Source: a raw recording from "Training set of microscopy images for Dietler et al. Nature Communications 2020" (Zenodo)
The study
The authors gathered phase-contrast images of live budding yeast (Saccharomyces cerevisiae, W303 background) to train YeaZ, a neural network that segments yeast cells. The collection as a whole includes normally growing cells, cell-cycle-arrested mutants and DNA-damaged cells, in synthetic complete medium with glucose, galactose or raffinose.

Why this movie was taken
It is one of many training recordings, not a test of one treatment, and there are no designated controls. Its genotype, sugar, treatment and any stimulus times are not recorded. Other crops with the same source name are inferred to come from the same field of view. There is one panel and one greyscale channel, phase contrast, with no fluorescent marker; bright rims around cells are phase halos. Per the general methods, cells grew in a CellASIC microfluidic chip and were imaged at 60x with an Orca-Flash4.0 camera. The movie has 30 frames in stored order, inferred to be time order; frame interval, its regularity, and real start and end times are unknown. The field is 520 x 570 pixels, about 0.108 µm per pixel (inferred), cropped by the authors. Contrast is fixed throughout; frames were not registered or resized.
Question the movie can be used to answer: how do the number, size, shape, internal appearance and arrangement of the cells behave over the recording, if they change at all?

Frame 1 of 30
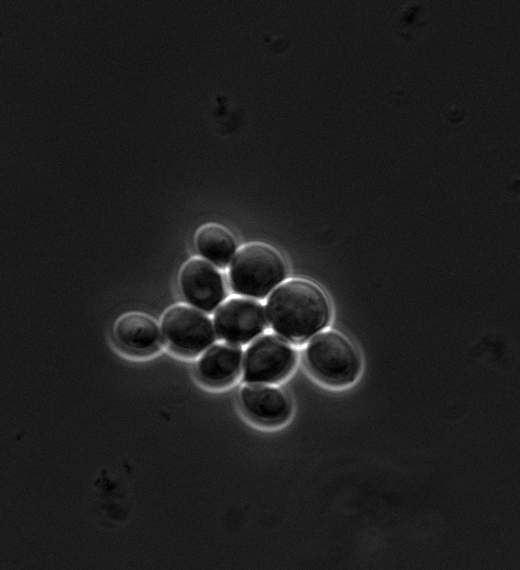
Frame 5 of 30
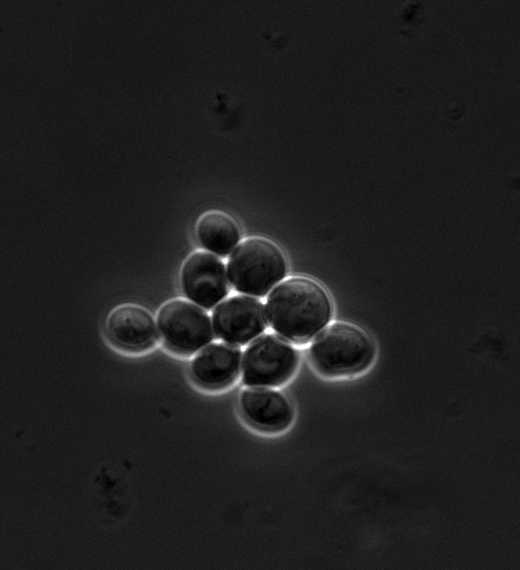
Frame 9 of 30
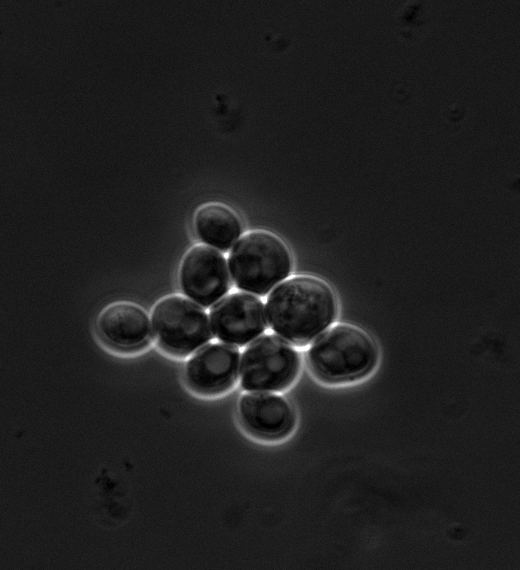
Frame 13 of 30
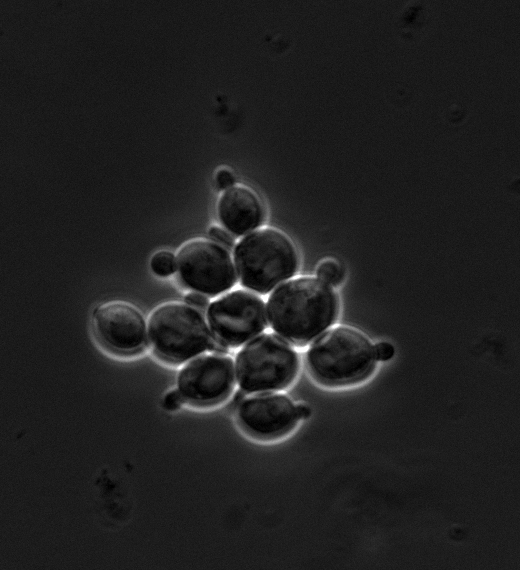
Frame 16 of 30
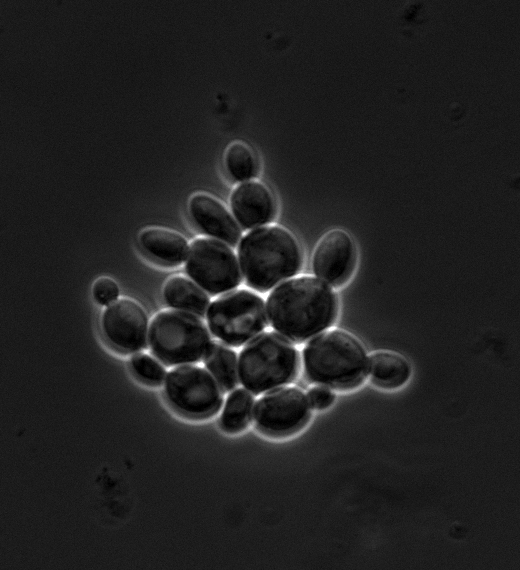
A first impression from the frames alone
Cells of different sizes bud nearly in unison after a delay about as long as a full budding cycle. Seen: no clear bud in frames 1-9, tips from frame 10, and nearly every cell budding by frames 13-14, though the cells differ clearly in size. The next buds appear at about frames 20-24. In this movie's own clock, the bud-free wait of at least nine frames is therefore nearly as long as the roughly ten-frame interval between rounds. Established: in steady growth, colony mates of different size and age bud at different times. Inference: a shared cue such as release from a G1 block or a nutrient shift. Growth continued during the wait, so starvation without growth is unlikely.

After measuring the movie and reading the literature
Arrested-looking yeast all bud almost at once
Eleven touching yeast cells of different sizes all enlarged without visible buds for nine frames, then eleven buds appeared within about four frames, which fits the lifting of a block before cell-cycle entry, though the cause was not recorded.

What cannot be tested comes first: no strain, medium log, Whi5 marker, frame interval or asynchronous control exists for this recording. The cause is therefore an inference from shape and timing.

The observation holds. Eleven touching yeast cells carry no visible bud in any of frames 1-9. Tips appear at frames 10-11, and by frame 14 there are eleven buds for eleven cells, seven assigned directly and four by position and elimination. Mean onset was frame 11.9 with SD 1.2. An automatic protrusion count was zero in frames 1-10 and rose from frame 11. Independent cells on a ten-frame cycle would cluster so tightly about once in 800 trials; colony mates are related, so this is only a guide. Frames are single, unprojected images without duplicates or a splice-like jump.

All eleven cells enlarged during the wait, with summed area up 25%. They differed 2.4-fold in area, and onset did not follow size (Spearman 0.14, p 0.69), but eleven cells cannot show that size is irrelevant, and interior buds may be seen late.

Several results narrow the claim. The second round, at frames 20-24, has seven or perhaps eight buds, one of them on a first-round bud; four mothers show none by frame 30. The comparison of the wait with a full cycle thus fits only the cells that rebudded, and the wait is a minimum because its start was not filmed. In the one other crop no new bud appears in frames 1-12, then three appear at about frames 13, 13-14 and 18, while one intact pair never buds. The delay repeats there; the unison is looser.

The best explanation is release from a block before Start, the point of cell-cycle entry, which stops budding but not growth. The source paper says the collection includes clnΔ arrested cells and describes a methionine-switchable CLN2 strain with elongated buds; many buds here are elongated. The nearest paper opened shows the same kind of strain waiting unbudded and then budding together after CLN2 is switched on, and cells without G1 cyclin keep growing while arrested. A B-type cyclin defect may add to the elongation and the partial second round. A nutrient shift is less likely but not excluded.

The source passages read do not describe this event; its figures and supplementary tables were unavailable. Block and release is well known, and this recording adds only an unlabelled example, so interest is low.

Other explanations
The percentages for rivals 2-5 compete with the pre-Start block; rival 1 can add to it.
1. B-type cyclin defect in addition (clb1-6Δ or cln*clb5,6Δ), with later buds as repeated budding without division: about 25%. For: elongated buds, incomplete second round, R bud keeps lengthening; both strains are in the paper. Against: several buds become plump and one first-round bud makes its own bud. Test needed: nuclear marker; not available.
2. Nutrient shift or recovery after loading: about 15%. For: sugar varies between experiments. Against: steady enlargement from frame 1, large cells, tightly packed colony. Growth does not exclude a mild shift. Test needed: medium log.
3. Release from mitotic (cdc20) or DNA-damage arrest: about 6%. For: both are in the collection and some neighbours could be former mother-bud pairs. Against: few dumbbells; both members of the L-ML pair enlarge (0.034 and 0.033 per frame).
4. Chance synchrony of related cells: about 3%. Against: the chance figures and the bud-free frames in crop_2; independence is assumed.
5. Buds hidden out of focus in frames 1-9: about 1%. Tips start small.

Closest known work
Nearest: PMC2797597 (Charvin 2010; passages read). cln1,2,3 MET3pr-CLN2 cells are blocked pre-Start with methionine; after a 20-min CLN2 pulse all show Whi5 exit about 18 min after pulse start, then bud and divide. Same: single cells in a flow device, unbudded block, budding together. Different: known strain, timing and markers; one pulse then re-arrest. Left as new: nothing beyond one more unlabelled example.
PMC13721752 (OPTO-Cln2; passages read): cells without G1 cyclin arrest unbudded, keep growing, and are released together by light; Cln2 overexpression gives elongated cells and aberrant budding. Different: optogenetic control.
PMC4016136 (passages read): model of colony synchrony under periodic MET3-CLN2 in cln3 cells. Different: repeated pulses, modelling.
PMC7665014 (source paper; passages read): describes the strains, not this behaviour.
PMC4180952 (passages read): transcript oscillation in clb1-6Δ cells; bears on rival 1 only.
The strain papers cited by the source (Rahi 2016, 2017) were searched for and not found, so not read.

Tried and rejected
Double budding: B and UL seemed to carry two buds each in frames 13-14. Counting 11 buds for 11 cells and following the bases fits one each, though four are by elimination.
Automatic protrusion count: usable to frame 14 of the main movie, unstable later and useless in crop_2.
First watershed leaked cell R into its neighbours; repeated with larger seeds.
Colony outline area not used after frame 11, because hole filling failed.
Converting frames to minutes from growth rate was rejected as circular.

